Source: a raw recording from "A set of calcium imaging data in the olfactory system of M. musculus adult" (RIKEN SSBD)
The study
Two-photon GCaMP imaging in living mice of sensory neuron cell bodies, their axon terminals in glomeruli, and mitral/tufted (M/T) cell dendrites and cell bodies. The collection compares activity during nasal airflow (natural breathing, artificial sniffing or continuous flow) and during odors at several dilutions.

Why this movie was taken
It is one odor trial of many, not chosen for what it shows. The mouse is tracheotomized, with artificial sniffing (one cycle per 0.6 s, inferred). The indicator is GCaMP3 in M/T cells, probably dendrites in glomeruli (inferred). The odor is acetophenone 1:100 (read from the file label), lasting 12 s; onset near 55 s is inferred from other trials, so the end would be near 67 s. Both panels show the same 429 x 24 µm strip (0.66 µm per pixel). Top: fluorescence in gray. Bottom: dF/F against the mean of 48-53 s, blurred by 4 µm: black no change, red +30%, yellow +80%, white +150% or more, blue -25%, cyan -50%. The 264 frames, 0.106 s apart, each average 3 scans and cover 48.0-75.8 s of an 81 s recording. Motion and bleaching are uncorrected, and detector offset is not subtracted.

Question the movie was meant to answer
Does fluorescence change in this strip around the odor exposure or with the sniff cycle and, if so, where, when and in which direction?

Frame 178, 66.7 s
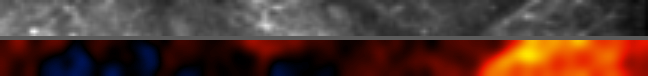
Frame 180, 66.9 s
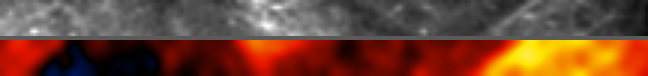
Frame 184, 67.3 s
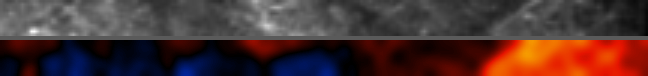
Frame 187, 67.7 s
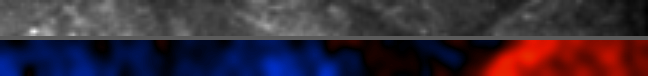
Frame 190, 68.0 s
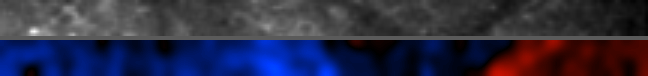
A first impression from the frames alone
One arch-shaped structure keeps its signal for about 3 s while surrounding dendrites dim. Frames: from 67.7 s the arch stands out as the neuropil falls. It stays at or a few percent above rest until about 70.3 s, then joins the low by about 71 s. Its later fall shows that it is not simply a constant-brightness object. The notes report the same place in two other trials at the same focus. Established knowledge: offset-responsive juxtaglomerular cells exist. Inference: it may be an offset-active tufted or other juxtaglomerular cell, a curved dendrite, or a cell inhibited later than its neighbours.

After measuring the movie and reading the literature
One olfactory bulb cell brightens after odor ends
In a mouse's smell center, one cell-sized ring dips and then brightens for about two and a half seconds just after an odor stops, while the tissue around it stays dim, in all three trials recorded at that focus.

What cannot be tested comes first: there is no stack, stimulus trace, no-odor trial or second odor duration, so a link to odor ending, rather than to a fixed delay from its start, and the cell's identity remain inferences.

The structure is real. It is one hollow ring or arch, 16-20 um wide, cut by the strip border. In 3 of 3 trials at this focus, with a mask drawn in another trial, raw fluorescence dips as the odor ends and then rises by 0.110, 0.046 and 0.181 of rest while its surround stays low; no shifted copy of the mask reaches these values, though the middle trial only just passes (0.035). The excess over neuropil also passes its null in all three. So 'keeps its signal' is an understatement: it is a transient of about 2.5 s, not a held or late-dimming signal. The fourth movie, at another focus, shows no arch and cannot test it. A second spot on the top edge does the same in 4 of 4 movies, marginally in one, so the arch is not unique.

Focus change fits poorly: drift is under 1 um and steady across offset, a neighbour is steady, and the same arch lights up in bouts at other times. Display processing and averaging of three scans cannot make a 2.5 s local event.

Before odor, the arch flickers every 2 s or so in 2 of 3 trials; in the third it is not above background. During odor the flicker is small in all three, and bouts of resting size, added artificially, would have been detected. This suggests suppression followed by rebound. Two results speak against a clean version: the arch is still brighter than rest during odor, which may be stray neuropil light or a real response hiding the bouts, and in one trial its two halves still covary slightly. I give suppression with rebound about 50%, and a plain OFF cell about 25%.

An earlier idea, that odor offset resets the rhythm, did not hold up well. Two trials align almost exactly, the third does not, and chance alone gives such a pair 8% of the time.

OFF cells, and resting-active cells inhibited by odor with rebound in four of seven, were described in 2013 (PMC3578271). What remains new is one more example, with slow resting bouts and a long odor. The source paper could not be reached. Other odor durations with a stack would settle it.

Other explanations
1. OFF cell without suppression, or a cell weakly excited during odor with bouts hidden by a plateau (about 25%). For: arch is above rest during odor; OFF cells are known (PMC3578271). Against: bouts of resting size added to the odor period would have been seen, but that test assumes no indicator saturation.
2. Structure entering focus after odor (about 5%). For: no motion correction or stack; texture match drops from 0.99 before odor to about 0.92, which could be activity or slight focus change. Against: that change occurs at odor onset, not offset; lateral drift at most 0.7 um; steady neighbour; the arch also cycles before and after odor.
3. Constant or later-dimming object, or a cell inhibited later than its neighbours (about 3%). Against: raw rise in 3 of 3 trials above all shifted masks, marginal only in other2.
4. Curved dendrite instead of a soma (about 15%, overlaps with the best explanation): the border cuts the shape; a closed hollow ring in some frames is against it.
5. Glial signal (about 5%): slow time course for; recurring bouts and inferred M/T expression against.
6. Airflow or pressure change when the odor valve switches (about 7%): cannot be excluded, since no stimulus or airflow trace exists; restriction to the arch and a second site argues against an optical artefact, not against a pressure response of those cells.

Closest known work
Nearest: PMC3578271 (opened), 'In vivo functional properties of juxtaglomerular neurons in the mouse olfactory bulb', 2013. Same: single glomerular-layer cells in mouse with calcium rises at odor offset that follow odor duration (3% of responders); 12% odor-inhibited; inhibited cells continuously active at rest, 4 of 7 firing above rest after odor. Differs: synthetic dyes, typically 2 s pulses, cell type not genetically defined. What is left as new is small: one more example, in a GCaMP3 recording with 12 s odor, and with slow resting bouts of about 2 s spacing (not described in the passages I read).
PMC3610170 (opened at keyword passages): apparent offset responses of M/T glomeruli in awake mice follow sniff bursts; differs because sniffing is artificial here.
PMC8059884 (opened at keyword passages): suppressive M/T dendrite responses; no single-cell offset bout in those passages.
PMC4219419, PMC8275716 (opened by keyword): no match to offset/rebound terms.
PMC6620393, PMC11275187, PMC6597857 (search openings only, not opened): superficial tufted cells mainly inhibited by nerve input in slices; rhythmic or burst firing of mitral cells in slices; inhalation-linked dynamics by cell class.

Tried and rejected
Masks chosen from the frames then measured, which also took in pixels of the second site: replaced by cross-trial masks. Correlation of arch halves without a null: it suggested activity during odor in other2 and other4; rerun with shifted-mask nulls, and other4 still slightly exceeds the 95% level. Post-offset alignment first computed with a filter that let the big offset bout leak in: redone from 71.4-72 s without that filter, and the novel claim was lowered. Focus or drift as main cause: rejected. Retained or delayed-dimming signal: rejected. Pooling other3: rejected, different focus and no arch signal.
Averaging and excerpting: I measured 8-bit display pixels (gamma inverted, lightly smoothed), not raw counts, and the blurred dF/F panel was not used. Averaging 3 scans (0.106 s) cannot create a bout lasting over 20 frames or alias a 0.6 s sniff. A heartbeat near 9.4 Hz could alias, but averaging damps it and it would not favour one arch; not tested directly. The excerpt leaves only 7 s of rest and about 4 s after the bout, so the rhythm is poorly sampled. Undetected display clipping is unlikely (0.04% of pixels).

